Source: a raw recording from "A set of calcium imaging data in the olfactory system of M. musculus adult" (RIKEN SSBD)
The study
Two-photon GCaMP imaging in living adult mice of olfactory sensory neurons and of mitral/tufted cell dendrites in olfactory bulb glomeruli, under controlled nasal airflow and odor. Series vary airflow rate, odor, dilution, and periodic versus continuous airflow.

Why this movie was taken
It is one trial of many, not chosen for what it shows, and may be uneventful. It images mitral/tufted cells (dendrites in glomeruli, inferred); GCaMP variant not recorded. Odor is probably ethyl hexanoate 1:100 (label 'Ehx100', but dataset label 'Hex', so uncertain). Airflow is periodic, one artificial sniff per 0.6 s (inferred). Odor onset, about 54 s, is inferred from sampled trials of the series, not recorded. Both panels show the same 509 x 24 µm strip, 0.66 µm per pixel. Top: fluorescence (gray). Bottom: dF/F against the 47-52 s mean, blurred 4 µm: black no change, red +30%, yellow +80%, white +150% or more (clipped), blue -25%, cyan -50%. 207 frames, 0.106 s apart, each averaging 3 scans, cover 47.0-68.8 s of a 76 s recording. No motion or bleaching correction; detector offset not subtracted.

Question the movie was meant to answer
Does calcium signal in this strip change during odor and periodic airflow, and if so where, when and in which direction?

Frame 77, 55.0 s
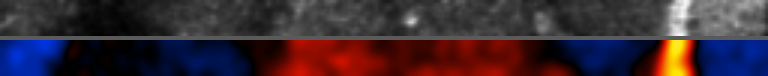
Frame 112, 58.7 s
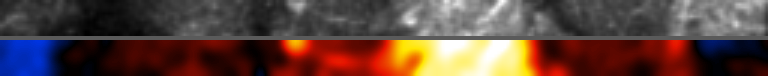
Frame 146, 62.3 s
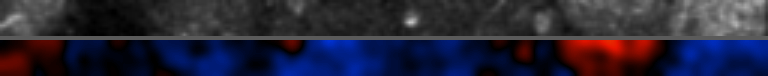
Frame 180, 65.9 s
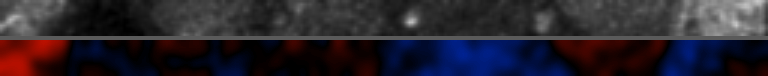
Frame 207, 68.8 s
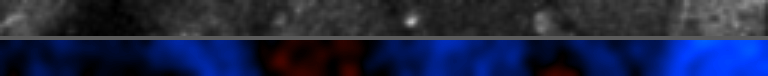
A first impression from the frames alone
Two middle units that rippled together before odor are split afterwards, with the responder held low for at least 7 s. Seen: before odor the middle tissue behaves as one block about 160 µm across. At 50.1 and 52.5 s it is raised throughout, most strongly in the part of the responder far from its neighbor. After odor, at similar sniff phases (65.6 and 66.3 s), the neighbor is up by about 15-18% while the responder sits slightly below its mean. The split is still there at 68.8 s. The kymograph through the responder's edge also shows slight rises before odor and mostly dips after it. Notes 9-10 describe a raised 'middle territory' without saying that it is the responder's former partner or that the responder dropped out. Inference: candidates are lasting receptor adaptation, presynaptic inhibition or depression of the same axons that carry the airflow signal, or an afterhyperpolarization in the tufts. If airflow and odor share the same sensory axons, heavy odor use would be expected to depress the airflow signal in that glomerulus selectively.

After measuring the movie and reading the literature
Strongest odor responder ripples less afterwards
In one mouse trial, the patch of olfactory bulb that responded most to an odor rippled about 40% less with each puff of air four to eight seconds later, while the patch beside it tended to ripple more; there was no blank trial or repeat, and other patches also became dimmer.

What cannot be tested comes first: there is no blank trial, no repeat and no view beyond 68.8 s. Everything rests on one trial, with 13 sniff cycles before odor and 6 late ones.

Two adjoining glomerulus-like units lie mid-strip. The right one (R) responds most to odor; the left one (N) less. Their separation after odor is real: the per-cycle difference N minus R never exceeded +3.2% before and averaged +11.7% late, changing sign at the border. Much of the first reader's description needs correcting. The units were never one block: their ripples differ by about 53 ms before odor, and irregular fluctuations are only weakly shared (r=0.39 against over 0.9 inside R). They are not decoupled later (r=0.63). R fell below baseline only from about 63.4 s, after N had dipped first.

The mean levels are weak evidence. Late means fell in 5 of 7 regions, R by no more than the right edge region, and N's final rise matches its own pre-odor trend. The low mean is therefore not a special feature of the responder.

The ripple is better evidence. R's sniff ripple fell to 0.59 of its pre-odor size, the only change among 7 regions that survives correction (permutation p=0.002). Pre-odor placebo windows gave 0.90-1.19, and removing the pre-odor bursts leaves 0.62. It was 0.38 earlier and partly recovered. N's ripple rose 1.62-fold, but p=0.020 does not survive correction. A noise simulation just reaches R's value at its 95% edge, so even this needs a repeat. The outer glomeruli kept their ripple (0.98, 1.07), so the airflow did not fail. Averaging, blur and unsubtracted offset act equally before and after odor; lateral shift is at most 0.2 pixel, though axial drift is not excluded. Bleaching fits poorly, because R was at baseline before it fell and its ripple partly returned.

The best reading is a local odor after-effect on the airflow-locked signal, at about 60%. Cause and mechanism are untested: receptor adaptation, inhibition and reduced excitability all fit, and only the postsynaptic side was imaged. The edge region responded to odor yet kept its ripple, which argues against a simple rule that bigger responses lose more.

The nearest paper opened, PMC13066794, reports suppressed responders and rebounding glomeruli for seconds after odor. PMC4585128 reports reduced odor responses from peripheral adaptation. What remains new is the ripple change under controlled airflow, seen in one responder in one trial. The probable source paper (Iwata et al. 2017) could not be read.

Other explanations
1. Slow spontaneous or state drift (about 30%; strongest for the mean): the late mean fell in 5 of 7 ROIs, and x160-245 was falling before odor. N's late mean matches its pre-odor trend. Against, for R: its pre-odor trend was slightly upward (extrapolated +4.2, observed -6.0), and its ripple loss exceeds pre-odor placebo changes. Needs blank trials.
2. Chance from few cycles (about 10% for R, higher for N): 6 late cycles; permutation p=0.002 for R and 0.020 for N; surrogate 95% ranges 0.59-1.57 for R (edge) and 0.70-1.41 for N (observed 1.62 outside).
3. Bleaching or indicator loss (about 3%): R's mean was at baseline first and fell later; ripple fell 41% while the mean fell 7 points; ripple partly recovered. A small contribution to the shared mean decline is not excluded.
4. Motion, focus or display processing (about 5%): shift at most 0.2 pixel. Projection is not an issue (single plane), but slow axial drift in a 24 um strip is not excluded by lateral registration. Averaging three scans and the 4 um blur would act equally before and after odor; the unsubtracted offset and fixed F0 scale amplitudes but cannot change a within-ROI ratio over time. The excerpt omits the start and the last 7 s, so earlier instability and recovery are unseen.
5. Receptor adaptation versus synaptic depression versus afterhyperpolarization: not separable here.

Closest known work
Nearest: PMC13066794 (passages opened): two-photon imaging of mitral/tufted glomerular dendrites in mice; after odor, population patterns invert, with suppressed ON-responders and rebounding glomeruli, for seconds. Same compartment, time scale and responder suppression. Different: in the passages read, no controlled airflow and no sniff-ripple amplitude. Left as new: only the size of the airflow ripple in one responder after odor, in one trial.
PMC4585128 (passages opened): mitral/tufted glomerular responses to odor reduced for minutes after 30 s odor, attributed to receptor-neuron adaptation. Same direction; probed with odor, not airflow.
PMC13116878 (passages opened): airflow contributes to glomerulus-specific basal activity; no after-effect of a brief odor in the passages read.
PMC6597857 (passages opened): artificial inhalation in mitral and tufted cells; clean-air responses taken late after odor, so the early post-odor period was not analyzed.
PMC7378796 (passages opened): baseline sniff-locking; no post-odor change found in the passages read.
PMC3027679 (searched inside): nasal flow and odor response in rats; no matching post-odor passage found.
Patterson et al. 2013 odor afterimage: not opened, known only from a reference list.

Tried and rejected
- One functional block before odor: rejected.
- Decoupling after odor: rejected; correlation did not fall.
- Low mean as a feature special to the responder: rejected; 5 of 7 ROIs fell.
- Neighbor's mean overshoot as an odor effect: not established; equals its pre-odor trend.
- Permanent or complete ripple loss: rejected.
- Low for at least 7 s: shortened to about 5.4 s.
- Pre-odor bursts as the cause of R's apparent ripple loss: rejected; ratio 0.62 without four burst cycles.
- Loss following odor response size: not shown; the edge ROI kept its ripple.
- Bleaching, lateral motion, global airflow failure: tested, not supported.

